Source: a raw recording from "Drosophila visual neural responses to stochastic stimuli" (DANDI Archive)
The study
The authors imaged neurons of the motion-detection circuit in the optic lobe of living fruit flies by two-photon microscopy during visual stimulation. They altered ion channel expression in single cell types to ask how the timing of their signals affects the speed tuning of motion detection.

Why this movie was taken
It is one of many recordings, not chosen for what it shows. By its label, this female is a genetic control: the slo (slowpoke potassium channel) overexpression transgene with no target cell type. Direction-selective T4 and T5 neurons carry GCaMP6f, brighter when calcium rises. Left: fluorescence, fixed contrast. Right: dF/F against each pixel's 25th percentile in this clip, -40.9% (black) to +207.0% (white), dim pixels damped. The clip covers 0 to 59.69 s, raw frames 1-780 of 12762, 4 averaged per frame (about 0.31 s), assuming 13 Hz; the series header says 3 Hz, taken as an error. The session included sine-wave gratings, but stimulus identity and times in this clip are not stored. Stripes or uniform flicker are probably stray stimulus light. Frames appear motion-corrected, so black margins and jumps can occur; bleaching is uncorrected. Scale and orientation are unknown, and no structures are labelled.

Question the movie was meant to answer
How does calcium in T4 and T5 neurons of this control fly behave during the visual stimulus session?

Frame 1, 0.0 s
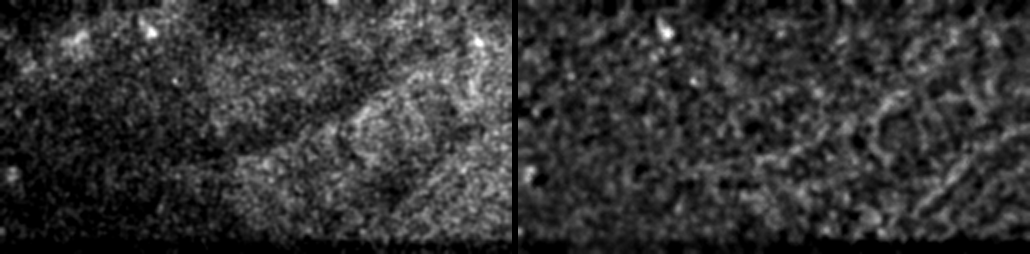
T4 and T5 neurons are the first direction-selective cells in the fly's motion pathway, and here they appear to be near resting calcium. From other work, T4 dendrites in the medulla compare inputs responding to brightening at neighbouring points, while T5 dendrites in the lobula do so for darkening. Differences in input timing and sign make each cell prefer one of four directions, and its axon ends in the matching lobula plate layer. Depolarization opens calcium channels, and GCaMP6f reports the calcium that enters. Slowpoke, a calcium- and voltage-gated potassium channel, helps repolarize neurons, so adding it to an input could change signal timing and speed tuning. This fly has the transgene but no target cell type, so its slo expression should be normal.

Dim GCaMP6f fills broad territories divided by darker bands, probably T4/T5 neuropil separated by tracts or unlabelled tissue; I cannot assign them to medulla, lobula or lobula plate. In dF/F, no territory is raised as a whole, arguing against a broad response now. One compact spot near the upper margin is elevated, possibly a local calcium rise. The thin lines along territory borders more likely reflect slight tissue displacement, and the scattered speckle is mostly photon noise.

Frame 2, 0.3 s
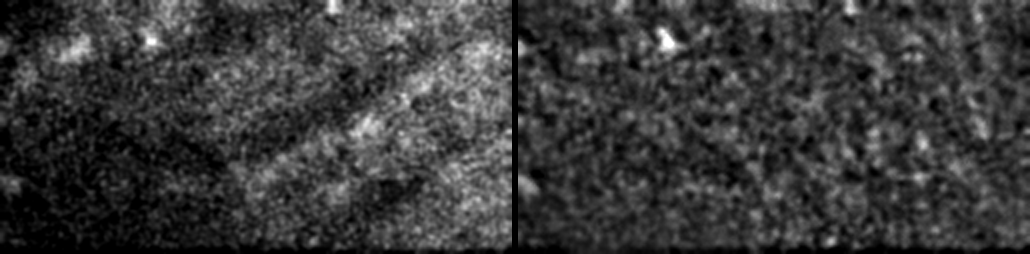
The T4 and T5 neuropil brightens slightly between the first two samples, by roughly 7% in its brightest parts once the background is removed. No territory stands out in dF/F, so this is at most a weak calcium rise. Other control flies recorded the same way also brighten at this point, so a stimulus event or an effect of starting the recording could both explain it.

The tissue's position changes too. The thin border lines and the ring-like outline in dF/F vanish together, while the territories beneath are redrawn as straighter oblique bands. Calcium could not rearrange the edges of neuropil in a third of a second, so brain movement is the better explanation, and it supports the earlier reading of those lines. It also makes the small brightening harder to trust.

The compact spot near the upper margin remains raised but has shifted slightly, as have other bright spots at the margins. This weakens my suggestion of a local calcium rise: a constantly bright neurite or cell body carried onto usually dim pixels would look the same.

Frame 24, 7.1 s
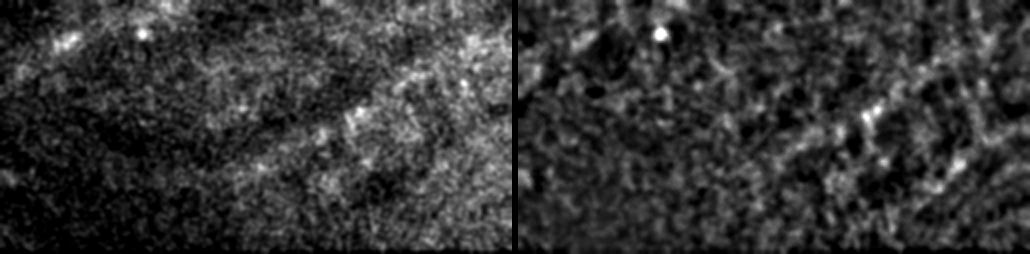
The T4 and T5 neurons show no lasting population-wide calcium rise: the slight brightening at 0.3 s is gone by 0.9 s, and after that no territory brightens as a whole through 7.1 s. What recurs is brain movement. The labelled tissue is well away from its usual place for the first two seconds, comes part of the way back, then jumps sideways again at 7.1 s. In dF/F the border of the large oblique territory is dark at 3.7 s, flat at 4.9 s, dark again at 5.8 s, then bright and beaded at 7.1 s, with a ring-like outline returning. Dark edges fit neuropil shifting away from the neighbouring unlabelled band, and bright edges fit it shifting toward that band. In other fly preparations, muscle contractions and gut pumping move the brain, a plausible cause here.

The upper spot is bright in raw fluorescence throughout and moves with the rest of the tissue. Its dF/F signal is therefore best explained by a steadily labelled neurite or cell body lying beside its usual position. The beads could include local calcium rises, but their alignment with the displaced border makes movement likelier. Small responses could be hidden beneath it.

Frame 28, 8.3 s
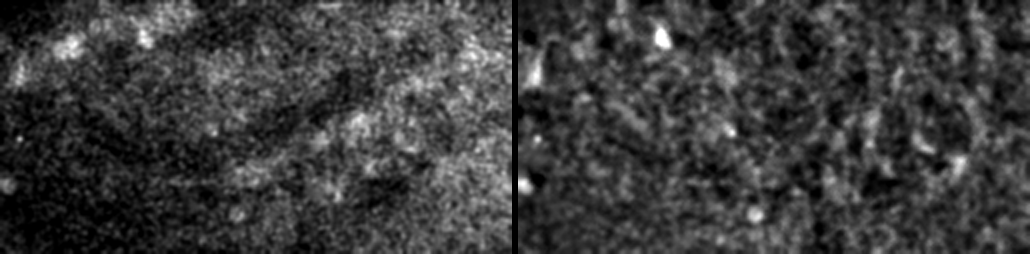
The T4 and T5 neuropil begins to brighten as a population at the end of this interval. Between 7.7 and 8.3 s fluorescence steps up across the upper and lower oblique territories, more than in the unlabelled tissue. Other control flies recorded the same way brighten at this moment in their clips, so a common visual stimulus, with a small calcium rise in answer, is probable. The change is faint and the brain is still displaced, so this rests on averaging over whole territories.

The beads along the oblique border look like displacement. They fade in dF/F within about 0.3 s of the last note, while the raw GCaMP6f territory stays about as bright. The tissue has slid back across the border but remains displaced sideways through 8.3 s. This explains why a bright spot at the side margin has a dark partner from 7.4 to 8.0 s and why the lower outline partly returns.

At 8.3 s a small round spot appears below the main territories, in raw fluorescence as well as dF/F, along with a short curved streak inside the lower territory. Each could be a local calcium rise, now with the population brightening beside it, or a process moved into view; one sample cannot separate these.

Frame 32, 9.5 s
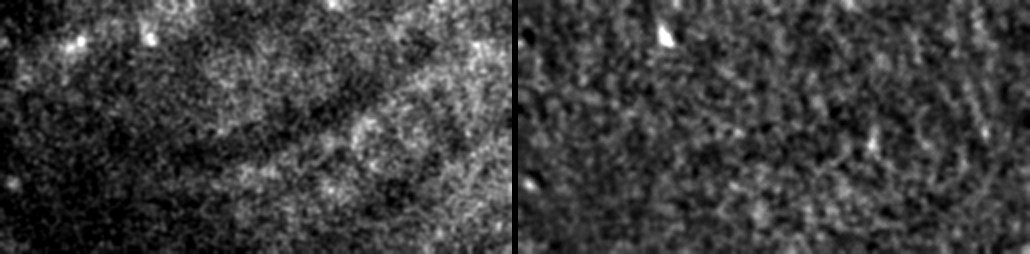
The T4 and T5 neuropil now shows a weak, territory-wide rise, probably a calcium response. By 8.9 to 9.5 s the upper oblique neuropil has brightened by roughly a tenth and the lower territory near the unlabelled tissue by up to about 30%, while the darkest, unlabelled tissue changes little. The bands in the far corner follow slightly later, near 9.5 s. The rise remains when the tissue displacement is taken out. Other control flies brighten at the same clip time, which points to a shared visual stimulus rather than to movement in this one brain.

The two small candidates from the last note do not last: the round spot and the curved streak are gone from dF/F by 8.6 s. In other fly recordings GCaMP6f signals usually fade over several hundred milliseconds, so such an abrupt loss better fits labelled processes leaving the focal plane, though a very brief calcium rise is not excluded.

A dark strip at the field's edge at 8.6 s shows the motion correction shifting the image. The brain then moves about halfway back toward its usual position by 9.2 to 9.5 s, and the border outlines flatten. The upper spot stays bright, consistent with a remaining sideways offset of a steadily labelled process.

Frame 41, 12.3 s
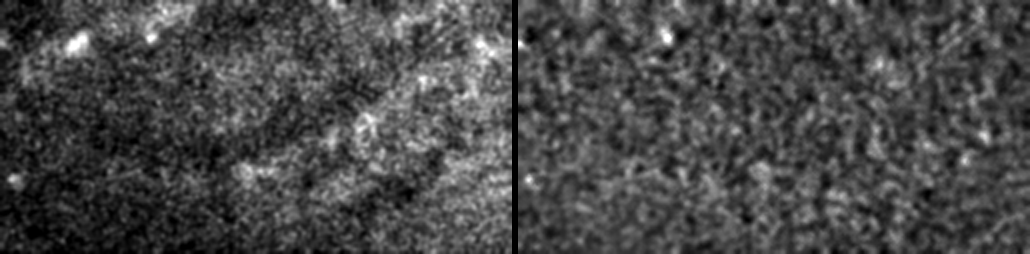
The T4 and T5 neurons add no clear further response of their own, but the whole field brightens steadily from about 9.5 s. By 12.3 s dF/F is raised about equally in the territories and in the unlabelled tissue around them. A calcium rise would add most where GCaMP6f is densest; this adds nearly the same amount everywhere, so it is probably light from the stimulus display reaching the detector. If so, the visual scene is growing brighter, as when a bright edge spreads across a screen. Local responses below the noise remain possible. Calcium held high throughout would also be missed.

The brain is steadier. A faint dark band along the oblique border at 9.8 s, probably a last small displacement, has flattened by 11.7 s, and only faint parallel lines return near the upper border at 12.3 s.

The upper spot shrinks in dF/F between 9.8 and 12.3 s and dips in raw fluorescence near 11.7 s. Since the tissue is moving back toward its usual place, a steadily labelled process returning to the pixels it normally occupies would lose dF/F in this way. A small change in focus or in local calcium could add to it.

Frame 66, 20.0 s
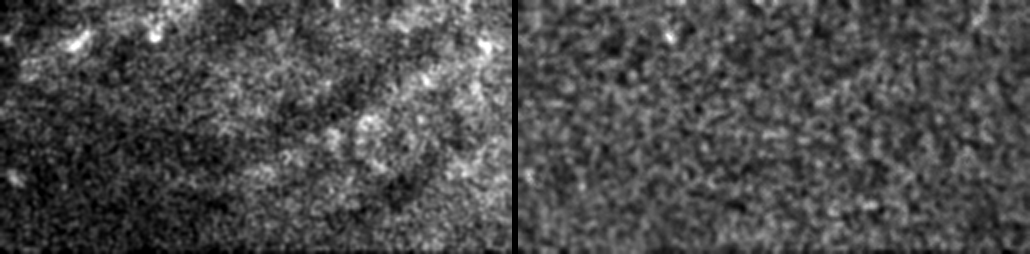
The T4 and T5 neurons show no separate territory-wide calcium rise through 20.0 s, although the whole field is now brighter. The added background levels off by about 14 s and holds to 20 s, lifting dF/F by roughly a third in labelled territories and unlabelled tissue alike. This uniform lift is probably stray light from a bright display, not calcium, and its long plateau fits a scene that stays bright. The dF/F flecks inside the territories change place from sample to sample and none grows or persists, so I would not call them local responses.

The main biological disturbance is a sudden brain shift at 17.2 s: the tissue jumps sideways, leaving a dark strip at the field's edge, and is back by about 17.8 s. The upper spot and the side-margin spot brighten together in dF/F as they are carried off their usual places.

This also explains the upper spot's apparent revival. In dF/F it weakens and stretches by 14.8 s, is strong during the shift, nearly disappears at 18.8 s and is compact again at 20.0 s, while its raw fluorescence stays bright. A steadily labelled process that moves with the brain is the best reading.

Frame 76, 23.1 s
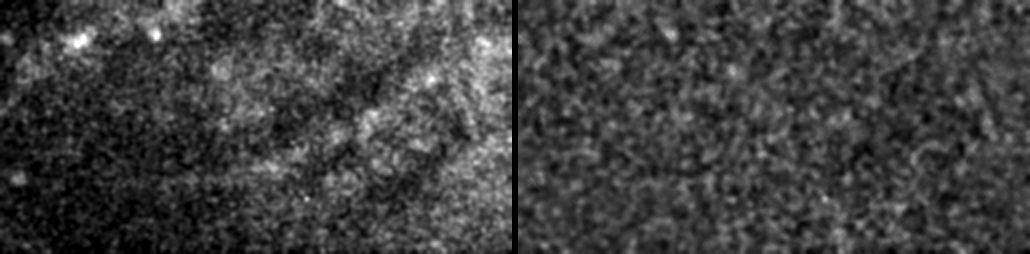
The T4 and T5 neurons still show no separate territory-wide calcium rise, but the background lift now drains away. Between 20.3 and 23.1 s dF/F falls by about half in labelled territories and unlabelled tissue together, so the display is probably darkening. A fall in calcium would be confined to the labelled neurons. At 23.1 s one compact patch at the end of the upper oblique neuropil brightens. A darkening edge is the kind of stimulus T5 neurons answer, so a local response is possible, but one sample is weak evidence.

The upper spot flickers. It is compact at 20.0 s, nearly gone at 20.6 s, back by 20.9 s, then weak and variable in shape through 23.1 s. A second labelled spot, at the side margin, also fades around 20.6 to 21.5 s and returns by 22.2 s in raw fluorescence. Two separate structures dimming within about a second of each other fits small shifts in focus, though their timing is not identical and local calcium in the upper process remains possible. A faint dark border at 22.5 s and a curved outline at 23.1 s also point to residual brain movement.

The pinpoint flashes at 20.9 and 23.1 s each last one sample and are too small and isolated to read as neuronal calcium; they are probably detector noise.

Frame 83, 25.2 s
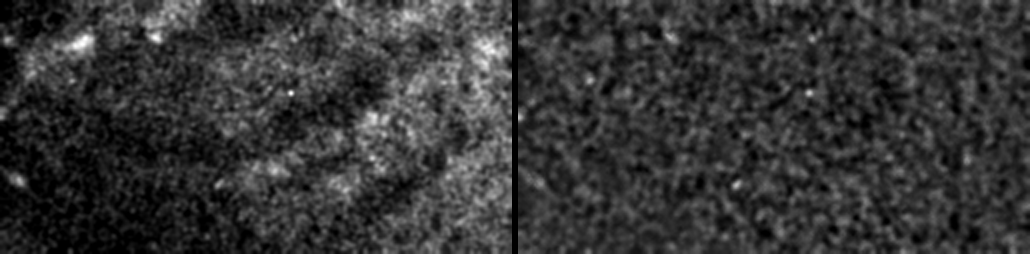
T4 and T5 neurites near the side margin probably respond locally here. A patch in dim tissue rises at 23.7 s, is nearly as strong at 24.0 s and has largely faded by 24.3 s, while the brain stays close to its usual position. In other control flies recorded the same way, much stronger local patches light up between 23.7 and 24.6 s. Shared timing favours a calcium response to the stimulus. The field is still dimming, so a dark edge passing the neurons' receptive fields, and hence T5, is a reasonable guess. Its streaky texture and the noise of this recording leave movement possible.

No whole territory rises. The background lift that affected labelled and unlabelled tissue alike falls to near its starting level by about 25 s, so the general dimming is probably display light fading, not a loss of calcium.

The upper spot keeps flickering: it is lost at 23.4 s, compact again at 24.0 s, nearly gone at 24.9 s and weakly back at 25.2 s. Losing and regaining signal within about 0.6 s fits a thin labelled process moving through the focal plane better than repeated calcium transients. The sharp flecks at 25.2 s appear in only one sample; the pinpoint ones are probably detector noise.

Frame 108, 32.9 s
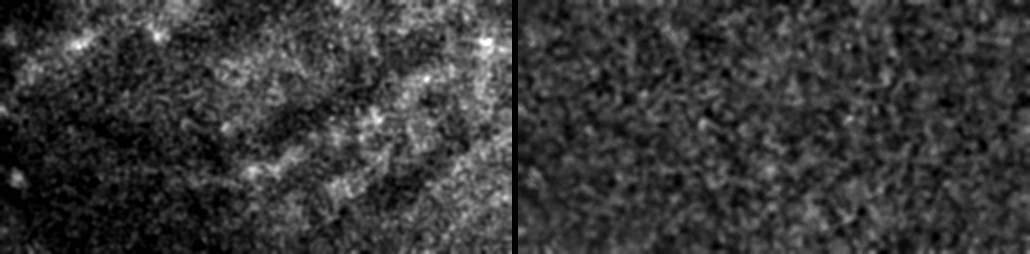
The T4 and T5 neuropil is quiet for most of this interval, then brightens weakly as a population from about 32.3 s. Until then the background is at its lowest, dF/F is flat, and even the bright and dark borders seen early in the clip are absent, so the display is probably dark and the brain is at its steadiest. At 32.6 to 32.9 s the upper oblique neuropil and the neighbouring lower territory rise together by roughly a tenth, while the darkest tissue rises much less. The tissue barely moves, so displacement is a poor explanation. Other control flies also brighten at this clip time, and the previous such rise was about 24.5 s earlier. A weak, stimulus-locked calcium response is the likeliest reading.

The upper spot is nearly lost at 26.5 s, returns stretched beside a dark partner at 27.7 s, then stays small and variable until it is faint again at 32.9 s. At 26.5 s the neighbouring bright structure looks blurred, which supports small focus shifts. At 31.7 s, however, the side-margin spot is dim while the upper one remains, so tilt or local calcium could still contribute.

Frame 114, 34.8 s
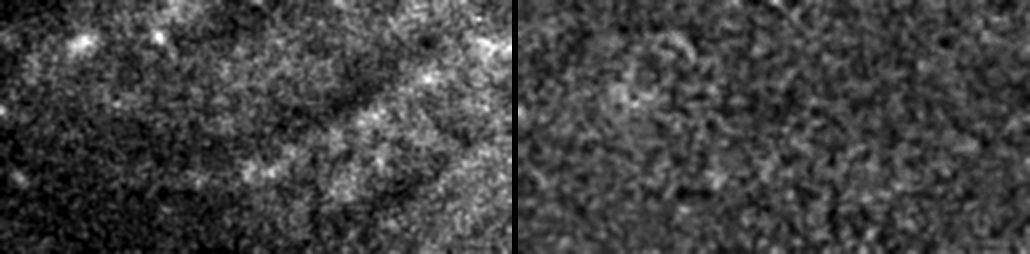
T4 and T5 neurons continue their weak population rise, and a stronger local response probably begins at 34.8 s. The bands in the far corner brighten by about an eighth at 33.5 to 34.2 s, a second or so after the upper neuropil, as expected if a moving stimulus reaches different parts of the retinotopic map in turn. The background, raised in unlabelled tissue too, also starts to climb, so the display is probably brightening again.

At 34.8 s a broken patch rises in dF/F in the dim region below the upper spot, with a curved streak beside that spot. The area was flat one sample earlier, and raw GCaMP6f also brightens there. The surrounding tissue has barely moved, so sideways displacement does not explain it. In other control flies local patches light up at just this clip time, so calcium entering a group of neighbouring processes is now likelier than movement, although a change in depth could bring other processes into focus. The small dark hole in distant neuropil is no deeper than ordinary noise and is weak evidence for tilt.

The upper spot stays bright in raw fluorescence but only weakly and intermittently raised in dF/F, consistent with a steadily labelled process.

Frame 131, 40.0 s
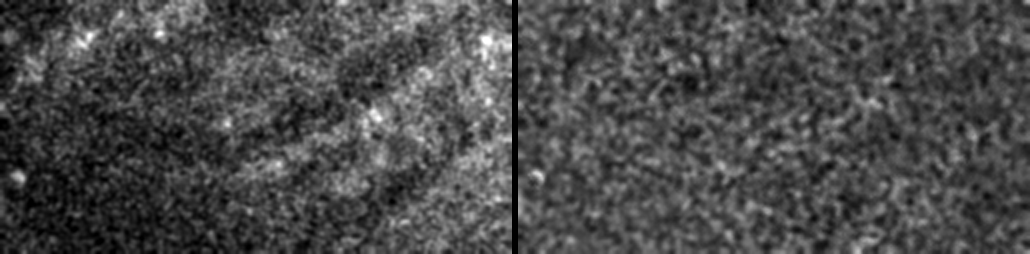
The local T4/T5 response probably sweeps across the tissue in about a second. The patch below the upper spot is still bright at 35.1 s but has shifted toward the side margin. It breaks up at 35.4 s, and a streak near the upper corner is bright in raw fluorescence and dF/F at 35.7 s, then has largely faded by 36.6 s. The brain moves very little meanwhile, and in other control flies bright patches travel toward the same margin at this clip time. Neurons in a retinotopic map would light up in turn like this as a moving edge crosses their receptive fields. A neurite tilting through focus could mimic the last step, where the upper spot also blurs.

No territory rises as a whole beyond the background, which climbs to a plateau by about 37 s in labelled and unlabelled tissue together. This is probably display light. Because the display brightens during the sweep, T4 neurons are the likelier source, but I cannot identify the cells.

At 40.0 s the lower side-margin spot brightens, forming a crescent in dF/F. That one-sided rim suggests a shifted, steadily labelled process or cell body, though a local calcium rise remains possible from this single sample.

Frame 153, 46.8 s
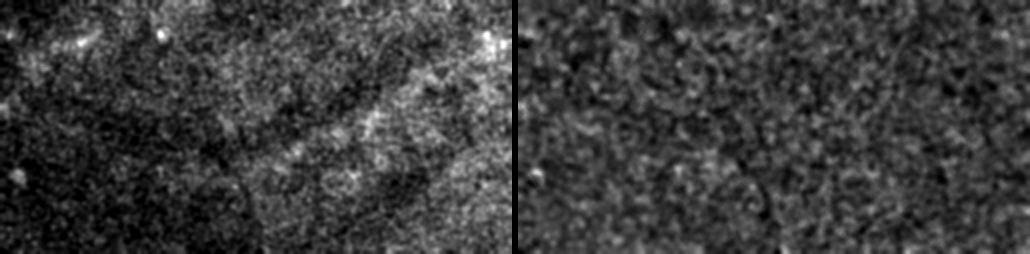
The T4 and T5 neurons show no territory-wide calcium rise of their own in this interval. The background lift, probably display light, stays high to about 44 s and then falls in labelled and unlabelled tissue together, so the dimming by 46.8 s is not a calcium drop. Flecks in the upper oblique territory are faintly raised in dF/F at 40.0, 42.2 and 44.6 s, but they are little stronger than the noise. The display is probably darkening at the end, when T5 neurons would be expected to respond, yet no local patch stands out by 46.8 s.

The small dark hole in neuropil at 42.2 s is no deeper than ordinary noise, so I would not use it to infer the brain's position. What does change is slow: the tissue is drifting past its usual place, the upper spot more than the side-margin spot, which implies slight rotation or deformation of the brain.

At 46.8 s a sharp curved dark line appears in dF/F where raw GCaMP6f shows a new edge around the dim lower territory. Such a thin outline probably marks a brief local shift or tilt, not falling calcium. The side-margin spot weakens near 45.5 s and returns by 46.8 s; a labelled process or cell body moving through focus remains likelier than a calcium transient.

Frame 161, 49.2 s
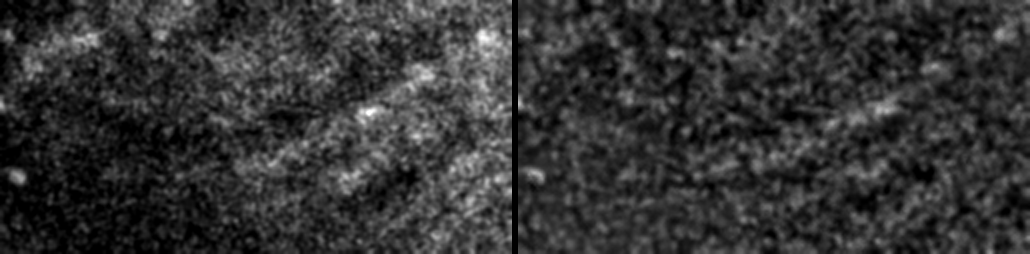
A narrow strip of T4/T5 neuropil along the edge of the lower oblique territory brightens, but brain movement is the better explanation. The strip is faint in dF/F at 48.3 s, patchy at 48.9 s and a nearly continuous band at 49.2 s, where raw GCaMP6f shows a sharp ridge. Over the same interval the tissue drifts and then shifts abruptly at 49.2 s in the direction that carries this bright edge over the usually dim band beside it. Dark streaks flank the strip, the side-margin spot brightens with a dark partner by 48.9 s, and a short streak in the dim territory at 48.9 s is gone by 49.2 s. Allowing for the shift removes about half the strip's contrast. The rest could be uncorrected rotation, a change in focus or a small local calcium rise.

The neuropil on either side does not rise, so this is not a territory-wide response. The background lift shared with unlabelled tissue continues to fall, probably as the display darkens. Other control flies show local patches near 47 s, but none stands out here, so any response at this site is weak. The curved dark line is gone by 47.1 s, supporting a brief shift rather than a calcium drop.

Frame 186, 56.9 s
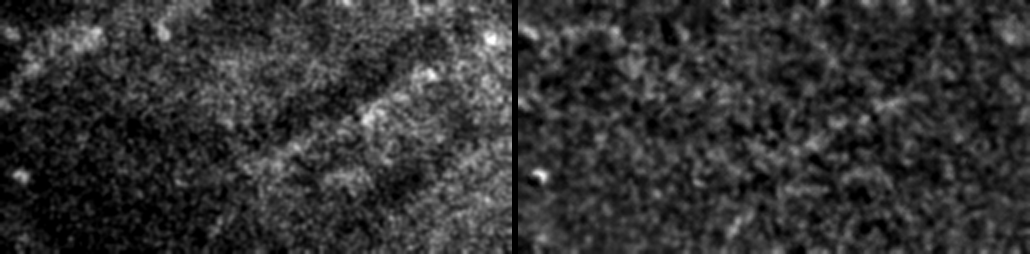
The T4 and T5 neurons are quiet again, with no territory-wide calcium rise from 49.2 s until the last sample or two. The background returns to its floor by about 50 s and stays there to about 56 s, so the display is probably dark and gives these neurons little to report.

The narrow border strip does not hold its signal: in dF/F it has mostly faded by 50.5 s and is hard to see by 52.9 s. At 56.9 s a thinner, broken line rises along the same border, raw GCaMP6f again shows a sharp ridge, a short streak appears in the dim territory, and the side-margin spot brightens beside a dark partner. The tissue had jumped again just before, by 56.6 s, in the same direction as at 49.2 s. The strip therefore appears when the brain is displaced that way, which strengthens the movement reading.

A faint mottled rise in the upper neuropil at 56.9 s is more interesting. The background begins to climb at about this time, roughly 24.5 s after its previous climb, so it could be the start of another weak calcium response. The simultaneous movement and the single sample keep this a guess.

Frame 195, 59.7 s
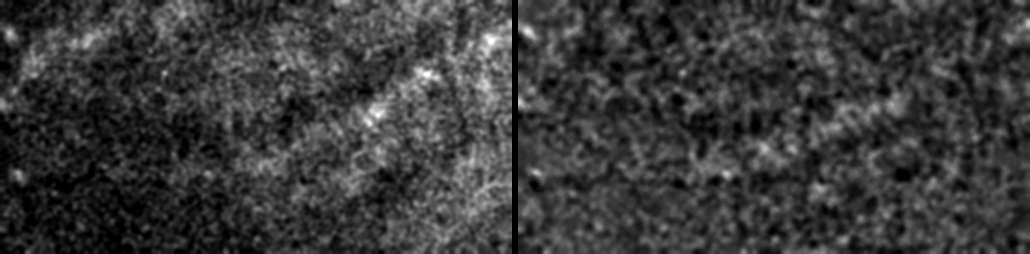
The T4 and T5 neurons end the clip with another weak, partly local rise that is probably stimulus-related. A patch in the upper oblique neuropil is bright at 57.2 s, the lower territory near the unlabelled tissue rises by roughly a tenth at 57.5 to 58.5 s, a patch inside the lower territory flares at 58.5 s, and the far-corner bands follow near 58.8 s. The order repeats that seen about 24.5 and 49 s earlier, and other control flies brighten at this clip time. The background also climbs in labelled and unlabelled tissue together, as if the display were brightening once more. The rise is the weakest of the three, and bleaching or drift out of focus may have reduced it.

The border strip behaves differently. It is lost by 57.8 s, returns in patches by 58.8 s, is a thin curved line running into the dim territory at 59.1 s, then a band at 59.7 s. It weakens as the brain moves back and strengthens as it shifts again, so a displaced labelled edge explains most of it. The upper spot flares at 59.1 s and is nearly lost at 59.7 s, which suggests focus change as well.

This minute therefore contains weak candidate responses rather than none. Without stimulus times, their direction tuning cannot be read.

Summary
T4 and T5 neurons compare brightening (T4) or darkening (T5) at neighbouring points, and each prefers one of four directions [PMC5582866]. Depolarization admits calcium, which GCaMP6f reports. This control fly carries the slo transgene without a target cell type, so slowpoke levels should be normal.

GCaMP6f fills oblique neuropil territories separated by darker bands. Three signals overlap. First, a uniform background climbs from about 9.5 s, holds from 14 to 20 s, falls by 25 s, and repeats about 24 s later, with a new climb from about 57 s. It adds nearly the same amount to labelled and unlabelled tissue, so it is probably display light, not calcium. Second, the brain moves: large shifts before 9 s and at 17.2 s, slow drift throughout, and smaller jumps at 49.2 and 56.6 s. These explain most border lines, the upper spot's early dF/F and most of the border strip. Third, weak rises confined mainly to labelled neuropil begin near 8.3, 32.6 and 57.5 s. Local patches appear at 23.7 to 24.0 s and, moving toward the side margin, at 34.8 to 35.7 s.

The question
The movie answers it partly. T4 and T5 calcium probably rises weakly about every 24.5 s, by roughly a tenth in most territories and up to about 30% in one at 8.9 s. Other control flies brighten at the same clip times, some with much stronger travelling patches, so a shared stimulus sequence is likely. Between these events, allowing for the background, the territories are quiet.

The confidence is moderate for the three population rises and for the 34.8 s patch, and lower for the 23.7 s patch. The signals are close to noise, movement accompanies the first and last rises, and calcium held high throughout would enter the baseline. Stimulus identity is not stored, so direction preference, speed tuning and the effect of slo cannot be read from one control clip.

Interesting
First, a patch in dim tissue brightens at 34.8 s, shifts toward the margin at 35.1 s and is followed by a bright streak at the upper corner at 35.7 s, with the brain almost still. This could be neighbouring neurons answering in turn as a bright edge crosses the retinotopic map. Confidence is moderate. Showing the same edge moving in the opposite direction should reverse or abolish the sweep.

Second, the background cycle may itself time the stimulus: brightening coincides with the 34.8 s sweep and dimming with the 23.7 s patch, as expected of T4 and T5 respectively. This is a guess. Imaging T4 alone and T5 alone under the same stimulus, with a photodiode on the display, would test it.

Third, the border strip at 49.2 and 56.9 to 59.7 s strengthens when the brain shifts one way and weakens when it returns. I am fairly confident that movement causes most of it, since translation, rotation and deformation of the brain are known to change recorded fluorescence [PMC12214772]. A calcium-insensitive red label in the same neurons would show whether any calcium signal remains.

